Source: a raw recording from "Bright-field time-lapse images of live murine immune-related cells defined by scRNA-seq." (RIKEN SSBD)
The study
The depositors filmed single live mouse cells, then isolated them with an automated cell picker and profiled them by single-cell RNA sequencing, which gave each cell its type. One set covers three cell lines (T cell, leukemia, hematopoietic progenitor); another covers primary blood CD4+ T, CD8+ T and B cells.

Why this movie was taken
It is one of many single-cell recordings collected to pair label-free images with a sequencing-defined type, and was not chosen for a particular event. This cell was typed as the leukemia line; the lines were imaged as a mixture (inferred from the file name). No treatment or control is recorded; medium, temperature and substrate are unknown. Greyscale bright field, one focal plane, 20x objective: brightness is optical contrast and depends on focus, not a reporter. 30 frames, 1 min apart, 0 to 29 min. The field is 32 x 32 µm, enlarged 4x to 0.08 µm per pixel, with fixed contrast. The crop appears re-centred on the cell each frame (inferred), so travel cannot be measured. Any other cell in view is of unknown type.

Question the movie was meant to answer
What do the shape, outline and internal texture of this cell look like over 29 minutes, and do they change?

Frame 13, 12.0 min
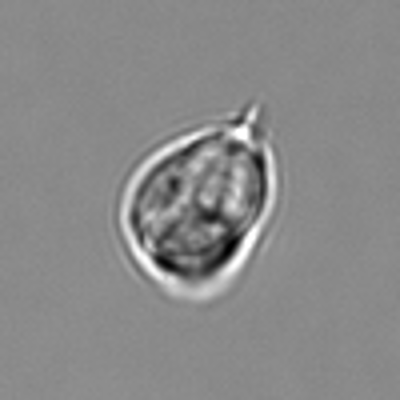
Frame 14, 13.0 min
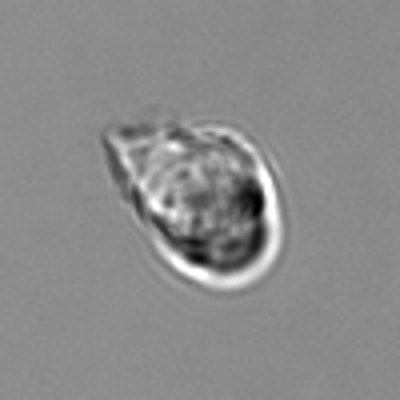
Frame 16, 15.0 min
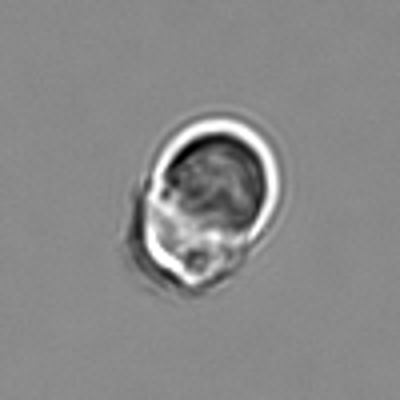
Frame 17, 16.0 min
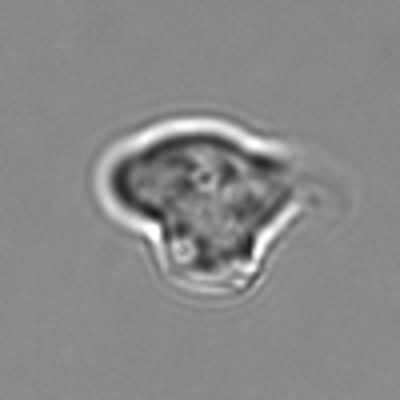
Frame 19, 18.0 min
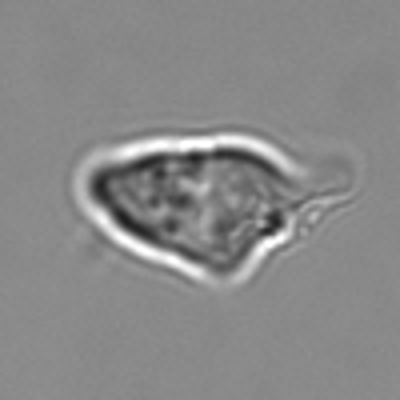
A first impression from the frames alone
The two kinds of membrane exchange front and rear roles between probing and sustained runs. Seen: during probing (frames 5-9, 17-27) the smooth, thick-rimmed end is the stationary rear and ribbed or crumpled membrane lies at the active side. In the sustained run of frames 10-12 this is reversed: a smooth dome leads and crumpled, spiked membrane trails. In frames 28-30 a filled lobe leads, with a tuft trailing in frame 28. Inference: the cell may have two polarity programs, a sheet-driven search with an adherent rear and a pressure-driven run with surplus membrane gathered behind. Exceptions are the fast step into frame 5 and the frame 15-19 advance, where thin membrane led, so the rule is partial. The notes treat the two fronts separately but not this exchange of poles.

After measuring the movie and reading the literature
No fixed swap of front and rear membrane
In one crawling mouse leukemia cell, crumpled membrane trailed in all five steps of two chosen runs but in only five of its seven fast steps, and its slow phases followed no front-rear rule, so a swap of poles between two movement programs is not supported.

The claim needs four tests. Two went against it: the smooth pole should be the rear in probing, but it is forward in 7 of 13 steps; and the pattern should depend on speed, but the trend is weak (rho 0.27, p 0.19). It should repeat in other leukemia cells; I found no pole exchange in 0 of 3 opened. Blind scoring with markers of cortex and focus could not be done.

Travel can be measured although the crop follows the cell. A faint fixed background registers between all 29 frame pairs, and debris in a sister movie moves with it in 4 of 4 steps. The two runs are real: 9.8, 9.0 and 5.6 um/min, then 7.0 and 6.3.

Part of the observation holds. Crumpled texture trails in all five steps of these runs, more consistently than in any of 28 time shifts, though the windows were chosen by eye. Yet it leads in the other two fast steps, 4->5 and 16->17, so the count is 5 of 7, not distinguishable from the null. A filled lobe does lead in 28-30. The first run, however, begins behind a faint thin sheet, clear in frame 9 at every threshold and weaker in frame 10; the smooth dome is plain only in frame 12. The sheet is no general rule either: faint signal is stronger ahead in only 12-14 of 26 steps.

In two sister cells a dark, thick-rimmed knob lies mostly behind (19 of 22 and 20 of 26 steps), but in the third only 13 of 22. Trailing texture is also inconsistent: 27 of 44 fast steps over four leukemia cells. One sister has a smoother front in fast steps (p 0.05) while its knob stays rearward, which is a change of front and not of poles.

Single-plane bright field could produce part of the contrast. In a near-round progenitor cell the same halo measure rises from 13 to 69 with no comparable polarity. Thick rim is therefore not a membrane type.

The simplest account is weakly polarised amoeboid crawling, with a leading margin that varies between sheet, ribbed membrane and filled lobe, and membrane gathered at whichever end is withdrawn. That is seen as shape only; adhesion, pressure, actin and myosin are untested, and passive drift is not fully excluded. The nearest paper I opened describes sheet- and bleb-based movement in leukemic T cells, the latter less persistent; related switches are known in zebrafish and Dictyostelium cells. What would be new, the exchange of poles, is not supported. The record does not mention it and no source paper was found.

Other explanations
1. Two polarity programs with exchanged poles (about 5%). For: 4 of 5 run steps smooth-forward, 5 of 5 crumpled-behind. Against: windows chosen after viewing, probing 7 of 13, fast steps 4->5 and 16->17 opposite, sheet ahead at run onset, 0 of 3 sisters.
2. Change of leading protrusion between sheet and bleb-like lobe with an ordinary rear (about 40% for frames 28-30; overlaps the best explanation). For: lobe leads 28-30, 16_87 trend p 0.05. Against: two steps in one cell, one-minute sampling, no cortex marker.
3. Focal height accounts for all of it (about 15%). For: 14_3 halo 13 to 69; mean halo 41 in the main movie v 18-19 in sister leukemia cells. Against: spikes and tufts are shapes focus alone would not create.
4. Passive drift or stage motion causes the run displacement (about 10%). For: 14_3, 4_15 and both plate-16 cells drift right and down; 4_15 210 um net of 216. Against: weak step correlation with same-plate movies (0.06-0.34), near-zero steps occur, protrusion and tail fit the direction. Debris follows the background, which validates registration but does not exclude flow.

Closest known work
Nearest: PMC2808253 (passages read). Human CCRF-CEM leukemia T cells move with lamellipodium front and uropod rear, or by blebbing after nocodazole. Same: sheet- and bleb-like movement in a leukemic line. Differs: drug-induced, and bleb-based movement is the LESS persistent mode, opposite to the proposal. Left as new: only the proposed pole exchange, which is not supported here.
PMC4328143 (passages read): zebrafish progenitors switch reversibly to a fast persistent stable-bleb mode with smooth spherical front and contractile rear. Differs: needs confinement to migrate, raised contractility.
PMC9563996 (passages read): spontaneous reversible mode switching within single NF1-deficient Dictyostelium cells. Differs: amoeboid and fan-shaped modes; pole exchange not in the passages read.
PMC4749172 (passages read): blebbing and lamellipodial WC256 sublines; cites switching between the two. Differs: separate sublines, electric field.
PMC9337749, PMC7028084, PMC3808352: not opened, search abstracts only.

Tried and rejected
Crop position as travel: the cell is near centre in every frame; background registration used instead and checked on debris. High-gain view saturated; dish-frame composites used. In 16_7, six steps with NCC below 0.5 were excluded. My first draft said the front is usually a thin sheet; a check went against it (12-14 of 26 steps), so it is withdrawn. It also called trailing texture a feature of fast runs; two of seven fast steps contradict it, so it is narrowed. Sheet signal in frame 11 depends strongly on threshold (2.2 to 21.5), because a high threshold leaves part of the body in the ring.
Data handling: centring the crop removes travel, single-plane imaging mixes height with texture, one-minute sampling hides intermediate states, and 4x enlargement adds no detail. Centroid steps include shape change. No frames were averaged or dropped, so the shapes are not averaging artefacts.

